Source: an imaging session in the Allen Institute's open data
# Visual cortex interneurons pulse at 4 Hz in a still mouse, and a minority climb with the beat

Several times a minute, the inhibitory network in this mouse's primary visual cortex sinks to a low level and then pulses, four beats in about a second. Most interneurons keep the beat, and many are less active while it lasts. A minority, commonest just under the cortical surface, climb with it. The rhythm belongs to stillness. When the picture on the screen changes and the mouse does nothing, the rhythm usually follows a second and a half later. When the mouse acts, it rarely does.

Electrodes have long detected such a rhythm. This session shows how it is shared out among 851 inhibitory cells, and how that division relates to the cells' other work: marking a change, following the body, and holding the picture in view.

## The circuit and the experiment

Cortical interneurons fall into a few families. Parvalbumin cells restrain the cell bodies of excitatory neurons, and somatostatin cells restrain their dendrites. VIP cells mainly inhibit other interneurons. Neurogliaform cells, common in layer 1, spread a slow, diffuse inhibition. Here all inhibitory families were targeted with the same fast calcium sensor, jGCaMP8s, so every family name given to a group below is a guess.

A five-month-old female mouse was imaged for an hour in eight stacked planes, each 400 µm wide, from 43 to 304 µm deep. That spans layer 1 to about the bottom of layer 2/3. Activity is given as percent change in fluorescence (ΔF/F). The neuropil, the mesh of fibres between cell bodies, is also inhibitory in this mouse and gives a pooled signal. Each plane was sampled 10.7 times a second, in a staggered order that samples the pooled signal about 43 times a second.

The thirsty mouse was at the first stage of a change-detection task. A stationary grating stayed on the screen for a median of 10 s, then switched between two orientations, taken from their recorded angles to be vertical and horizontal. Licking too soon postponed the change. A lick within a second after it, a hit, earned water. Of 272 changes, 91 were hits and 16 brought free water. In the first 20 minutes the mouse hit 70% of the changes that required a lick, where its habitual licking would have scored 27%. It then worked in spells, and scored 9% in the last 20 minutes.

The mouse almost never ran. It gave its wheel brief, mostly backward shoves, lasting a median of 0.8 s. It also sat through 99 changes without a lick or a shove for five seconds on either side. These still trials show the visual response apart from those actions.

## The inhibitory network pulses at 4 Hz

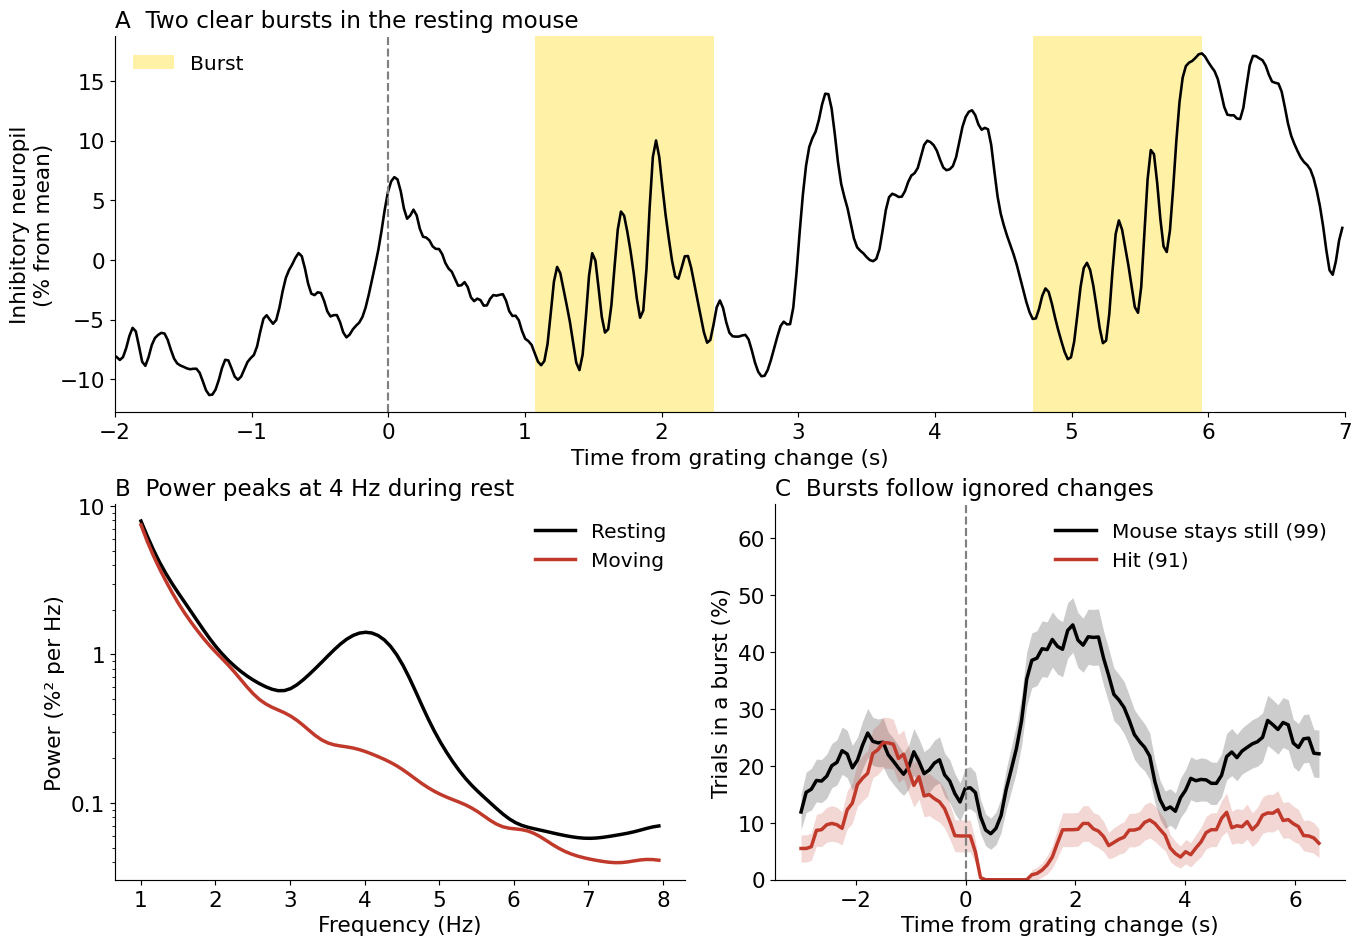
The neuropil produced 456 bursts of rhythm, 7.5 a minute (panel A shows two; shading around curves in all figures is the standard error). A burst here means at least 0.7 s in which the rhythm was more than twice its usual size. Random signals with the same spectrum gave only 18 to 41 such episodes. The frequency was 4.0 Hz, the median burst lasted 0.96 s, and the fluorescence swung by about 6% from trough to peak.

Bursts filled 22% of the time at rest and 2% of the time the wheel was moving (panel B shows the spectra). They also filled 12% of the still moments within ten seconds of a lick.

Cell bodies took part at every depth. Even with the surrounding neuropil removed in full, 536 cells (63%) rose and fell in step with the beat, and only 37 ran against it. A shaking brain should brighten some cells and dim others in more even numbers. The count is rough, since the beat in a typical cell body was only a fifth larger than in its surroundings. The rhythm is not a faster heartbeat disguised by slow sampling, because the delays between the staggered planes fitted a wave near 4 Hz.

This is very probably the 3–5 Hz, alpha-like rhythm of mouse visual cortex, which other work ties to the loop between cortex and thalamus (Nestvogel and McCormick, 2022). A shared input from that loop would explain why cells across more than 250 µm of depth keep the same time. The thalamus was not recorded here.

## An ignored change sets off the rhythm, after a delay

On 71 of the 99 still trials, a burst began between 0.5 and 2.5 s after the change (panel C above). Nearby still moments chosen at random were followed by a burst 43% of the time, and none of 2,000 such draws matched the real trials. The median delay was 1.5 s. The network first responded to the change, then sank, and began to pulse on the way down. After hits, a burst began in the same window on only 11 of 91 trials.

The delay suggests a rebound. As the excitation from the change drains away, the loop with the thalamus may fall into its oscillating mode, unless the arousal that comes with movement prevents it. A hit combines movement, licking and water, so any of them could be what blocks the burst.

Two observations limit this account. The rhythm does not need a change, since only 29% of bursts began within three seconds of one. It also did not visibly blind the mouse. During working spells, the mouse hit 17 of 26 changes (65%) that had a burst in the preceding second, and 69 of 101 others (68%). Other work finds that the rhythm weakens the responses of visual neurons (Einstein and colleagues, 2017). A right-angle turn of the grating may be too easy to reveal a cost, and 26 trials could hide a modest one.

## Some superficial cells climb while the network is low

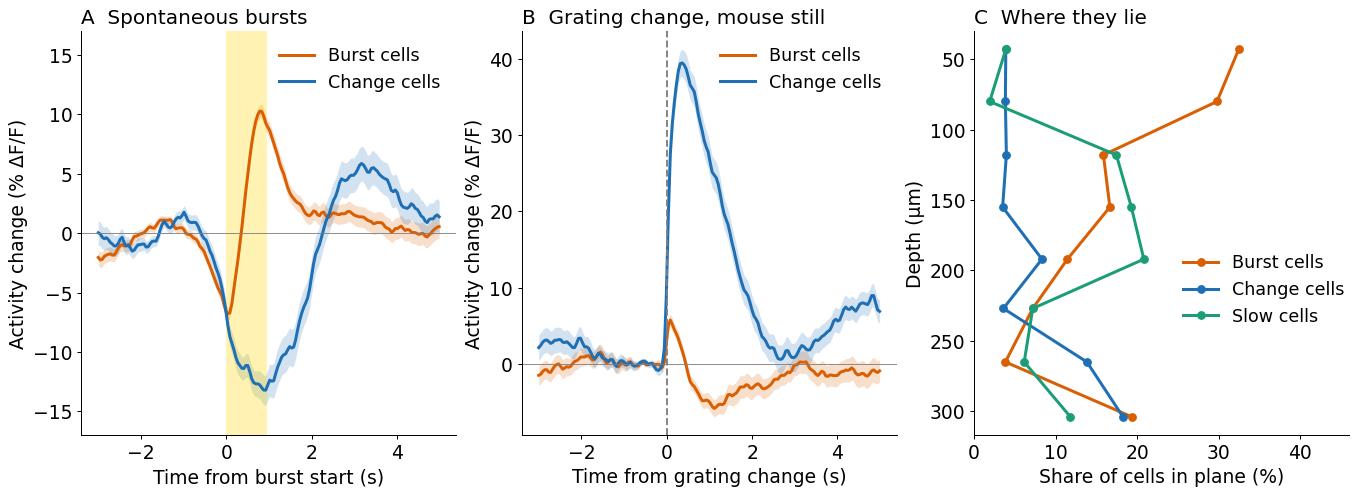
Keeping the beat and becoming more active are different things. Across 276 bursts that came well after any change, 549 cells (65%) ended the burst less active than they had been a second or two before it. Much of that fall was activity subsiding after a shove, which preceded about half of these bursts. After a shove, three quarters of the cells fell and the average cell lost 11%. When the wheel had been still for three seconds, a third fell and the average cell lost only about 1%.

In contrast, 137 cells (16%), called burst cells here, ended the burst more active. They dipped with the others as it began, then climbed to 10% above their earlier level, measured on bursts not used to pick them (panel A). They climbed about equally with or without a preceding shove. Each cell kept its role: responses to early and late bursts correlated at 0.93 across cells.

Burst cells made up 31% of the cells at 43 and 80 µm, roughly layer 1, and only 7% between 192 and 265 µm (panel C). Their share rose again to 19% in the deepest plane. Most burst cells (86%) followed the beat. A grating change drew only a small blip from them, followed by a dip (panel B).

Their rise goes with the rhythm. When the population sank without pulsing, burst cells fell by 5%. When it sank and pulsed, they rose by 3% over the same window. Their exact number is less sure, because they brighten against a dimming background. Half of them, 68, rose reliably even with no allowance for that background.

In molecularly identified cells, Bugeon and colleagues (2022) found that most parvalbumin cells and a few other subtypes, one of them neurogliaform, were most active in the resting, oscillating state. Superficial burst cells could be that neurogliaform subtype, and the deep ones could be parvalbumin cells. If so, a burst might shift inhibition toward layer 1, where long-range feedback reaches the dendrites of excitatory cells. The match is imperfect: in that study another neurogliaform subtype favoured running, and subtypes that favoured the oscillating state generally had less of their axon in layer 1.

## A small, deep group announces every change

On still trials, a change excited 320 cells (38%). The share grew from 25% in the upper four planes to 61% in the deepest two. Another 80 cells appeared suppressed, although only half of these dimmed before their background was removed.

The response was very unequal. Just 63 cells, 7% of the population, rose by more than 20% each and supplied 45% of the summed increase. These change cells made up 16% of the two deepest planes and 4% elsewhere. As a group they rose by 36% on trials not used to pick them, and they rose on all 99 still trials. Their signal stayed above half its peak for about 1.2 s (panel B above). After the mouse's last hit, when it had given up the task, they still answered with 33%.

Change cells behave as near opposites of burst cells. Fifty of the 63 fell during bursts, and the group dropped by 12%, or about 7% when no shove came first. Across all cells, a stronger response to change went with a deeper fall in bursts (rank correlation −0.35). It is tempting to conclude that burst cells silence them, but the fall does not need burst cells. Change cells fell by 12% in lulls with the rhythm and by 11% in lulls without it, when burst cells were falling too. A withdrawal of excitation is the simpler explanation.

These cells also seem to depend on having a pattern to look at. When the grating was removed at the end of the session, 55 of the 63 fell, and the group sank lower than in any equally long stretch of the task. They were also low before the first grating appeared. Somatostatin cells are known to respond well to large stimuli (Bugeon and colleagues, 2022), probably by pooling excitation from a wide area of cortex. They are the best guess for this group.

## A shove of the wheel recruits more inhibition than a new picture

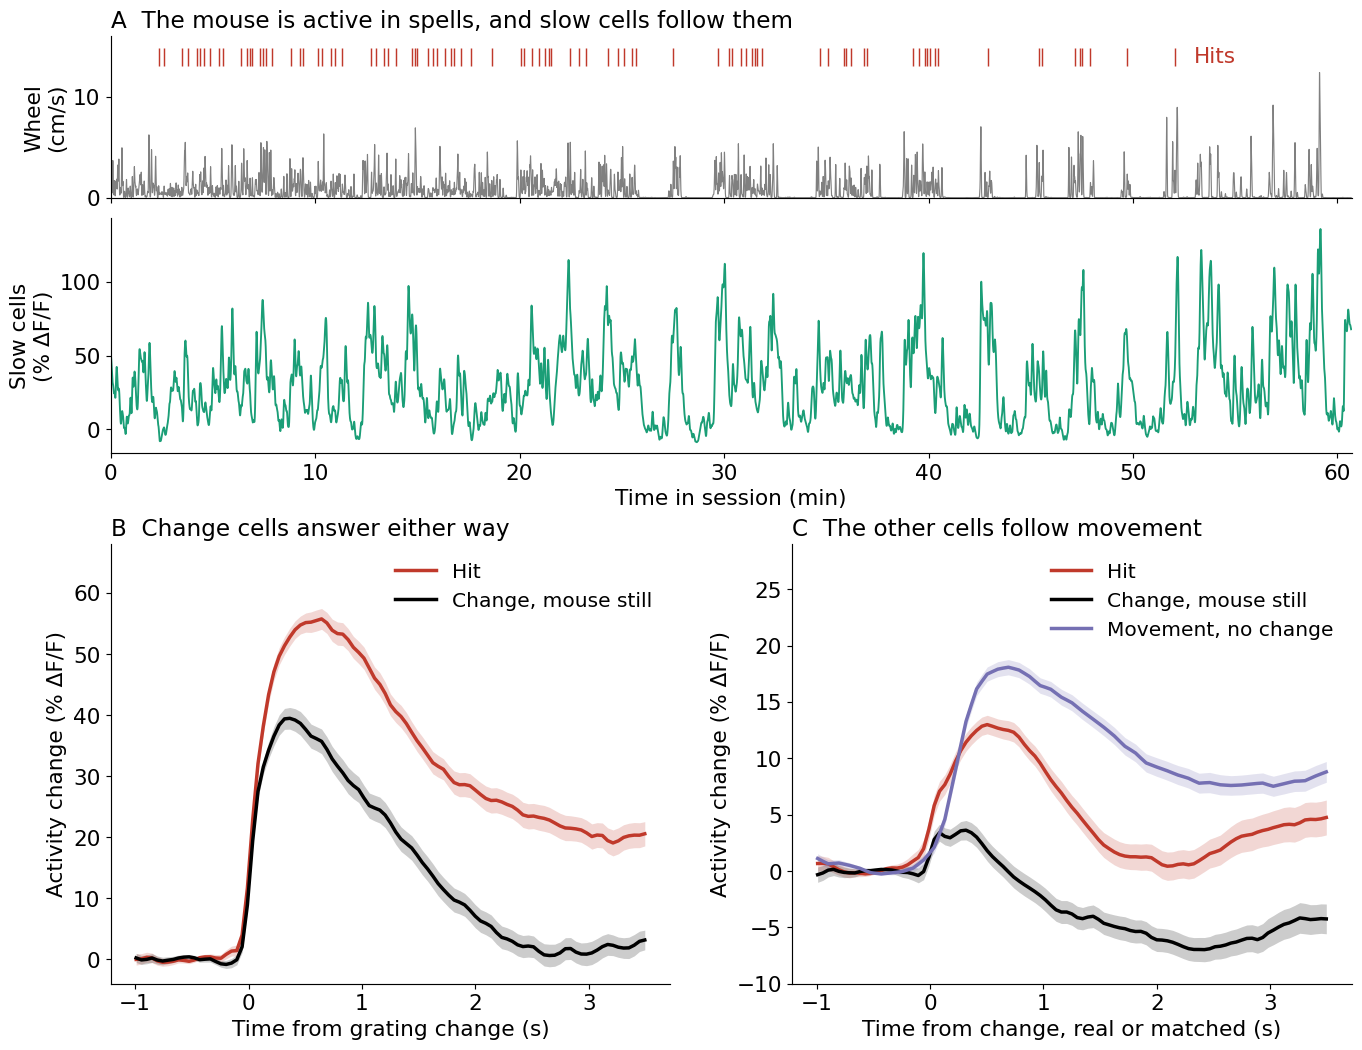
In 213 movements made away from any change, 761 cells (89%) became more active and 35 became less so. The average cell rose by 17%, against 5% for a grating change in the still mouse. Licking was not required, since the 16 movements without licks gave 21%. A few cells dimmed abruptly with each shove, probably by slipping out of focus. The widespread rise is unlikely to share that cause. It had the same sign in nearly all cells, and it remained at 8% after brief shoves had ended.

Every hit came with a wheel movement, and this could account for most of what distinguishes hits. Cells outside the change group rose by 11% on hits and 2% on still trials. A movement at the same delay, with no change and no water, raised them by 13% (panel C). The cells that gained most on hits were the ones most driven by movement alone (correlation 0.75).

Change cells rose by 50% on hits against 36% on still trials (panel B), and they too responded to movement alone. At this early stage of learning, the larger inhibitory response on successful trials therefore needs no separate signal for reward or decision, although a small one could be hidden. Motor and neuromodulatory inputs are plausible sources. So is vision itself: if the eyes move with each shove, the stripes sweep across the retina. No eye or pupil measurements were available to separate these.

## Slow cells track the mouse's active spells

A third group, of 96 cells (11%), stayed active between movements while the mouse was working and subsided when it rested (panel A above). They averaged 27% during pauses within working spells and 6% during long rests. Their fluctuations persisted for about 10 s, against 1.7 s in change cells. They formed 19% of the cells between 118 and 192 µm and only 3% in the top two planes. None was a change cell, and only five were burst cells.

Slow cells hardly noticed a grating change (−1%), and only a quarter followed the 4 Hz beat. They do not signal commitment to the task. In the last minutes of the task, when the mouse fidgeted but earned nothing, they averaged 45%, compared with 26% in the first 20 minutes. General arousal fits better.

When the grating finally disappeared, 95 of the 96 rose, by 67 percentage points on average, while the wheel stayed still. Leaving change cells aside, three quarters of the other cells rose too, though the average rise was only 24 points. That single event may reflect arousal, since slow cells were not unusually active on the blank screen before the task. Still, their depth and their link to movement resemble VIP cells, whose contrast preference is opposite to that of somatostatin cells (Millman and colleagues, 2020). The two families inhibit each other, which could explain why slow cells surged just as change cells fell.

## Inhibition holds the picture for as long as it is shown

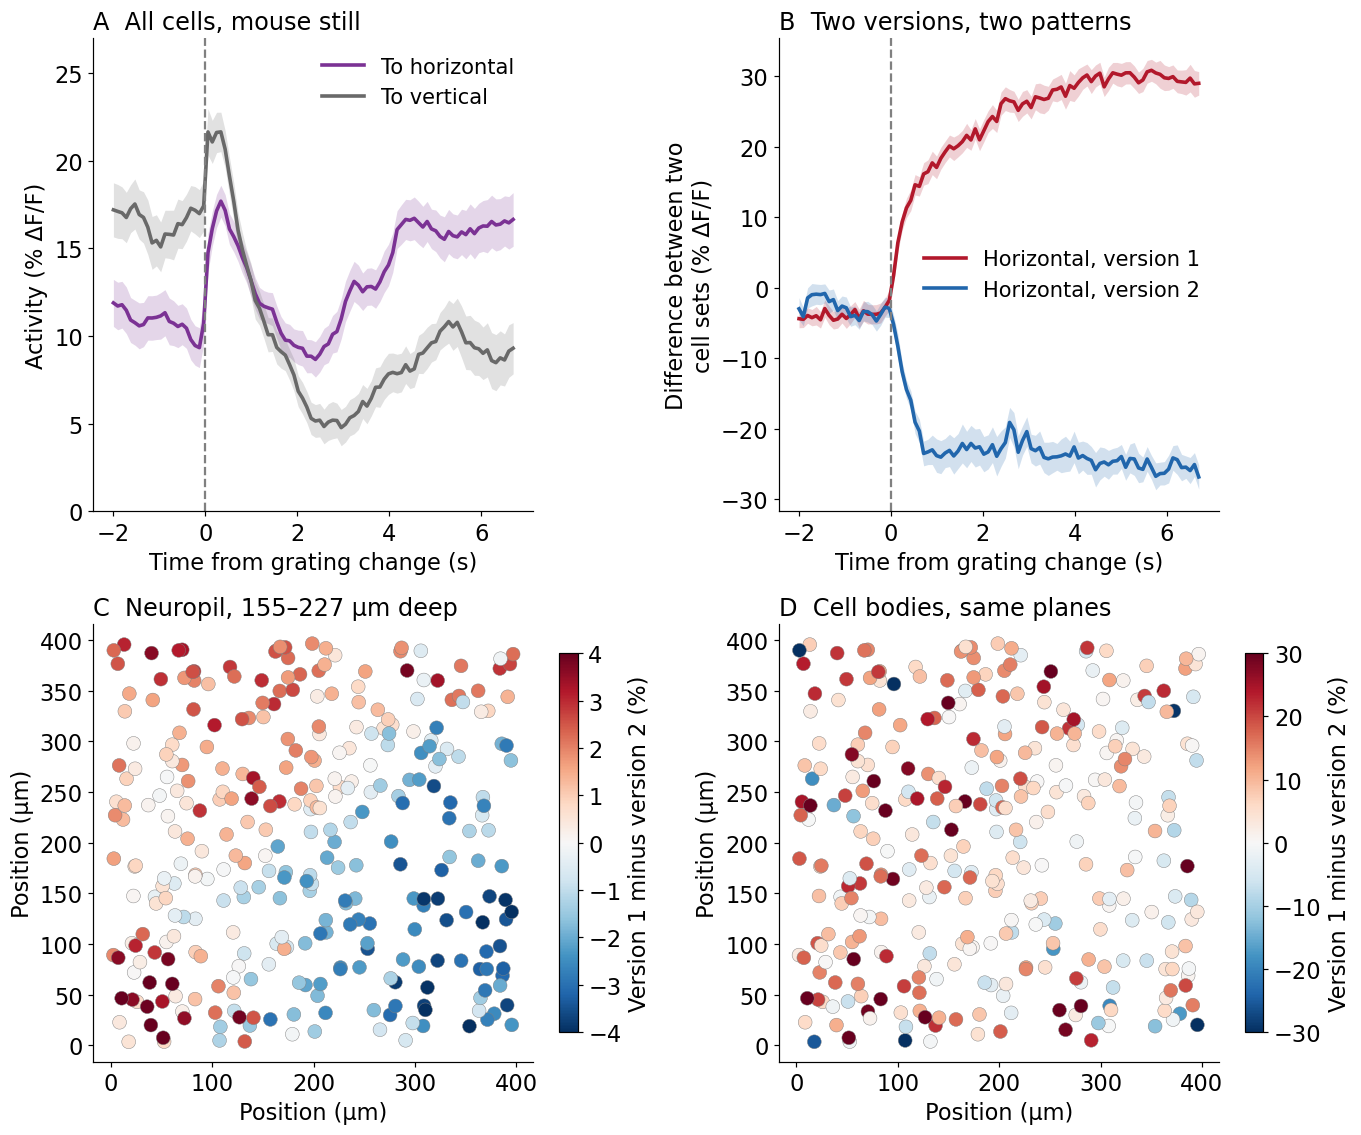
The response to a change faded, but the cells went on reporting what was on the screen. Between 3.5 and 6.5 s after a change, 365 cells were more active for horizontal stripes and only 69 for vertical. In the still mouse the population settled at 16% under horizontal stripes and 9% under vertical (panel A). The imbalance gave no behavioural advantage: changes to horizontal earned 44 hits and changes to vertical 47.

More surprisingly, the cells distinguished gratings of the same orientation. Each orientation came in two versions, rotated by 180°, which presumably moves the light and dark bars. The two horizontal versions drove different sustained activity in 442 cells (52%), and the two vertical versions in 199 (23%). Movement, licking and time in the session did not explain this. Cells chosen in the first half of the session for preferring one version or the other kept that preference in the second half, with no sign of fading over six seconds (panel B). In the last second before a grating was replaced, the population identified which of the four it was on 96% of held-out trials. It was right for 41 of the 43 gratings that had stood for more than 20 s.

In the neuropil, the preference between the horizontal versions formed broad patches, a few hundred micrometres across and about 3% above or below the plane's average (panel C). The pattern repeated between halves of the session (correlation 0.88), although its border shifted with depth. Cell bodies followed it only weakly (rank correlation 0.22; panel D).

The patches may be the stripes themselves, laid onto the cortical map of visual space. That map was not measured, but the vertical versions gave a weaker pattern at roughly right angles, as expected. Each interneuron would then add its own sample of inputs, sensitive to light or to dark, on top of that coarse image. Interneurons are often described as averaging over their neighbours, yet these apparently retained the position of the bars for tens of seconds. Small eye movements may help keep the signal fresh.

## Few cells are silent, and the sparse ones lie at the top

Only 116 cells (14%) showed neither a detectable response to the changes nor a preference among the gratings. They were 19% of the upper five planes and 4% of the deepest two, and their signals were as clean as the others'. Of these, 103 responded to movement.

Activity was dense and shared. The median cell was measurably above its floor 39% of the time, and 89% of cell pairs were positively correlated. Only 21 cells showed the opposite style, a flat baseline broken by rare large events, and 13 of them lay in the topmost plane. Those 13 produced a median of 28 large events in the hour, typically 120% in size and 2.6 s wide. They tended to fire together, and 56% of their events fell in the tenth of the hour when the deeper cells were most active. Layer 1 thus holds both the highest share of cells that climb with the rhythm and cells that wait minutes between large events, perhaps because only the strongest surges of shared input recruit them.

All of this comes from one patch of cortex, in one mouse, on one day. The three groups are regions of a continuum, and nothing here shows that training produced them. Familiar stimuli are known to evoke a similar rhythm (Gao and colleagues, 2021), so the delayed bursts could grow with experience. The session does make a testable prediction: burst cells, slow cells and change cells, concentrated at successive depths, should prove to belong largely to different molecular families.

